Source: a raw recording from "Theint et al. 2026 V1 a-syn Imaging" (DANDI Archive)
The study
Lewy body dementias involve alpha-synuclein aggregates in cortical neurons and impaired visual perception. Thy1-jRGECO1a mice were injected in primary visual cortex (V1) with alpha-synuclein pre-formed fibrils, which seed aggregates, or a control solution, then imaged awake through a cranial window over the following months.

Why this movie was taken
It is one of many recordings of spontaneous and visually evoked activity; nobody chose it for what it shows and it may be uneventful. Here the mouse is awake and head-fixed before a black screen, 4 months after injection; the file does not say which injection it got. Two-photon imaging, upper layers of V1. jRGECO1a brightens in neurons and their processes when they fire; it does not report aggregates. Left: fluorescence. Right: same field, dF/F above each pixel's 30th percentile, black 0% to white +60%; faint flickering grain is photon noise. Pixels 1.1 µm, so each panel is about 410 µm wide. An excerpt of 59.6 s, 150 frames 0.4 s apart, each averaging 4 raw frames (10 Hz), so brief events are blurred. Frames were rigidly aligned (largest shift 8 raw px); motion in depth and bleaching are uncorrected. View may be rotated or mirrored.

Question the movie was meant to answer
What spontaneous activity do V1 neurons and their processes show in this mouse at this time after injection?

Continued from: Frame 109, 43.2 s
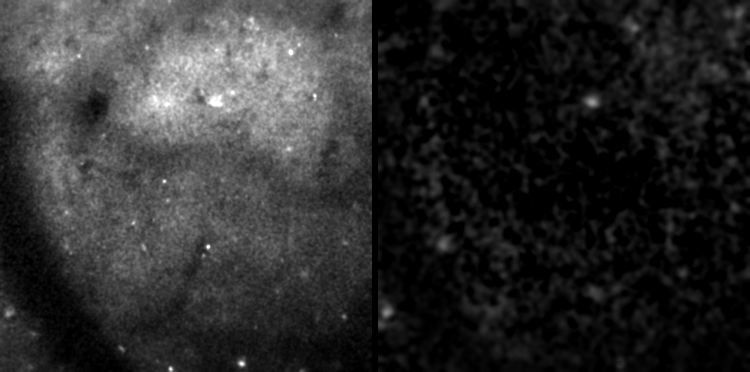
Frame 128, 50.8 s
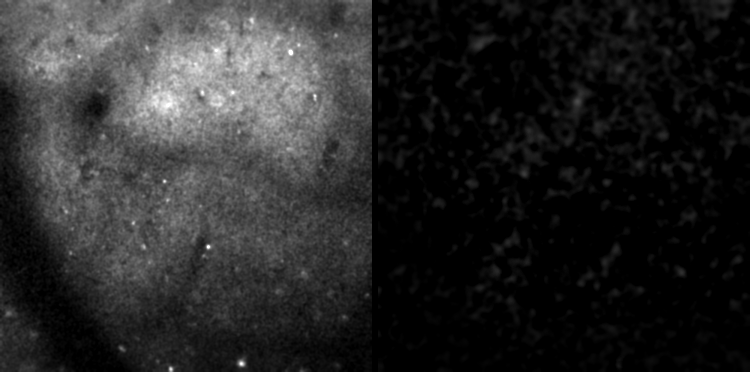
The network settles into its longest and probably deepest quiet of the excerpt, as common input weakens and calcium clears from the fine processes. Neuropil lifts once more, weakly and patchily, to about 3% above baseline at 44.8–45.2 s, carries less at 45.6 s and almost none from 46.0 to 50.0 s, with its lowest level at 49.2 s. Ring-shaped profiles, puncta and small dark gaps stay similarly sharp from 45.6 s onward, so movement explains this slow fall less well than the view changes at 27–28 s could have, although bleaching or a slow drift in depth could deepen it.

The central cell stays bright at 43.6 s, loses most of its excess at 44.0 s and then shows a dim centre within a brighter rim, probably a nucleus surrounded by cytoplasm. The ring profiles and puncta remain in view while it fades, so a burst of spikes at 43.2–43.6 s followed by calcium clearance is the best reading.

At 47.2 s, compact structures across the large vessel and beyond the dark streak rise weakly, perhaps independent firing. By 50.4–50.8 s a faint lift returns, mainly in the bright neuropil; a spot there borders a small dark gap, so displacement could produce it.

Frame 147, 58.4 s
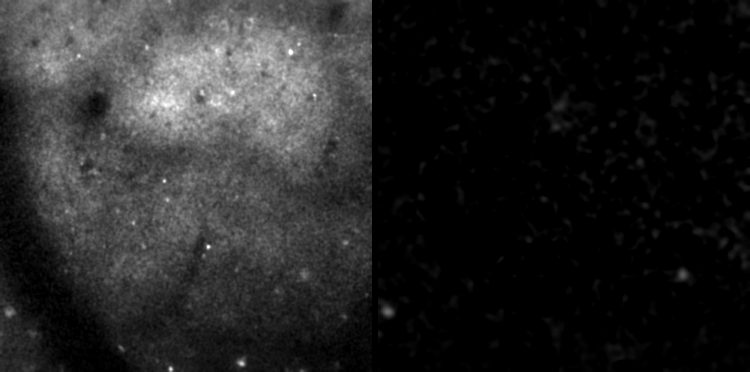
Common input to the neuropil probably makes one last weak attempt and then stops, leaving sparse single-cell activity against a nearly silent background. The faint lift strengthens by 52.0 s, mainly in the bright neuropil and toward the adjoining field edge, thins by 53.2 s and is almost gone by 54.4 s. It stays low through 58.4 s. The central pair and dark streak remain recognisable, so loss of focus alone is a poor explanation, though bleaching could deepen this late baseline.

As the lift thins, the tapered neurite beyond the small vessel becomes the strongest local signal, at 52.8 s and again at 53.6 s. It brightens in the place and shape it had at 0.4, 5.6, 21.6, 31.6 and 36.0 s while the surrounding view is steady, which favours calcium in one recurrently active dendrite or axon.

The compact structure beyond the dark streak is raised at 53.2 s, loses its excess by 54.4 s and is clear again at 58.4 s, in raw fluorescence too. The one across the large vessel is already up at 57.2 s and strongest near 58.0 s. Their different timing suggests separate bursts more than one shared drive, although local refocusing remains possible. A small tapered structure between the large vessel and the streak, perhaps a soma with a dendrite, is raised weakly at 55.6–56.0 s. No population burst appears.

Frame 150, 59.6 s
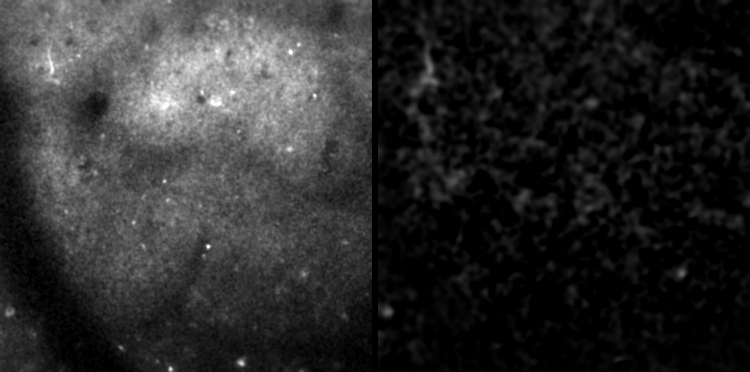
A weak common input probably returns to the neuropil as two single-cell events wane, and the excerpt ends while it is still raised. Neuropil is still silent at 58.8 s. It then lifts within one step at 59.2 s, by only a few percent and mainly in the bright neuropil and toward the adjoining field edge, and by 59.6 s extends toward the middle of the field while fading at that edge.

A short neurite beyond the small vessel, in the place and shape of the one seen at 31.2 s, appears with the lift and sharpens at 59.6 s, forking at one end. Calcium in a branching dendrite driven by the same input would do this, and at 31.2 s it also appeared as neuropil rose. However, the central pair and a punctum at the far side of the bright neuropil re-emerge without matching dF/F peaks, so refocusing may contribute.

The structure across the large vessel dims from 58.8 s and the one beyond the dark streak from 59.2 s, compatible with calcium clearing after separate bursts. Overall, spontaneous activity here combines sparse, recurring events in a few cells and processes with intermittent neuropil lifts that grew much weaker after the first seconds.

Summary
In upper V1, calcium rises in neurons that spike and in dendrites receiving strong input, and jRGECO1a reports it. Diffuse neuropil signal sums many fine axons and dendrites, while compact signals probably come from small somata or single neurites.

Without visual stimulation, the neuropil rose and fell together across the field. The strongest elevation was already under way at 0.0 s, reached about 18% above baseline at 0.4–0.8 s and was nearly gone by 2.4 s. Later lifts were about 8–10%, for example at 3.2, 10.4 and 11.2, 24.8, 27.6, 31.2 and 42.8 s, mostly falling within a second or two, consistent with brief recurrent or arousal-related input. The last 15 s were nearly silent; bleaching or slow depth drift may deepen that.

Sparse compact events recurred in the same few places: one central soma (4.8, 28.0, 43.2–43.6 s), its smaller neighbour with a thin dendrite (14.4, 19.6, 27.2, 30.8, 35.2 s), a tapered neurite beyond the small vessel (0.4, 5.6, 21.6, 31.6, 36.0, 52.8–53.6 s), a soma between the vessels (31.6–32.0 s) and a ring-shaped soma (39.6 s). No synchronous burst of somata occurred.

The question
The movie answers this partly. Spontaneous activity looks sparse and mostly uncoordinated at the level of single cells: isolated somata or processes brighten for about 0.4–1.5 s against intermittent, field-wide neuropil signal. The best single-cell evidence is at 14.4, 19.6, 39.6 and 43.2–44.0 s, and for the neurite at 5.6 and 36.0 s, when the surrounding view was steady. The two largest bursts of the neuron with a dendrite did not fall on neuropil peaks. The best evidence that neuropil lifts are not just a change in laser power or detector gain is that steady puncta, including one beside the dark streak, kept nearly the same contrast (about 5% lower) while the neuropil around it rose by nearly a fifth between low and high periods.

Firing rates cannot be given, because averaging blurs brief events and depth movement mimics some of them, most clearly at 26.8–28.0 s. One mouse of unknown injection shows no effect of fibrils.

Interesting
1. The tapered neurite came on in six separate episodes with the same shape, usually for one or two frames, often without a neuropil peak. It is probably a recurrently active dendrite or axon; confidence is moderate. The structure across the large vessel also fluctuated repeatedly (0.0, 10.0–11.2, about 26, 34.0, 36.0, 58.0 s), but drift through focus is harder to exclude there. Volumetric imaging with a calcium-insensitive second fluorophore would separate these.

2. Neuropil lifts coincided with visible shifts of the tissue at 3.2, 24.4–24.8 and 27.2–27.6 s, but many others did not, and overall the size of a neuropil step was only weakly related to how much the view changed. Two other recordings, one from this mouse and one from another, show swings of similar size with steadier tissue. Network input is therefore plausible for most lifts, movement for some. Recording pupil, locomotion and whisking, with depth correction, would test whether neuropil signal follows arousal.

3. Several puncta, including one beside the dark streak, stay bright from 0.0 to 59.6 s without matching dF/F peaks. They could be indicator held in lysosomes, which is reported in Thy1-jRGECO1a mice (PMC6181368), autofluorescent lipofuscin or fixed processes. Their persistence is clear, their identity a guess. Spectral imaging, then lysosomal and phospho-alpha-synuclein staining of the same field, would identify them.

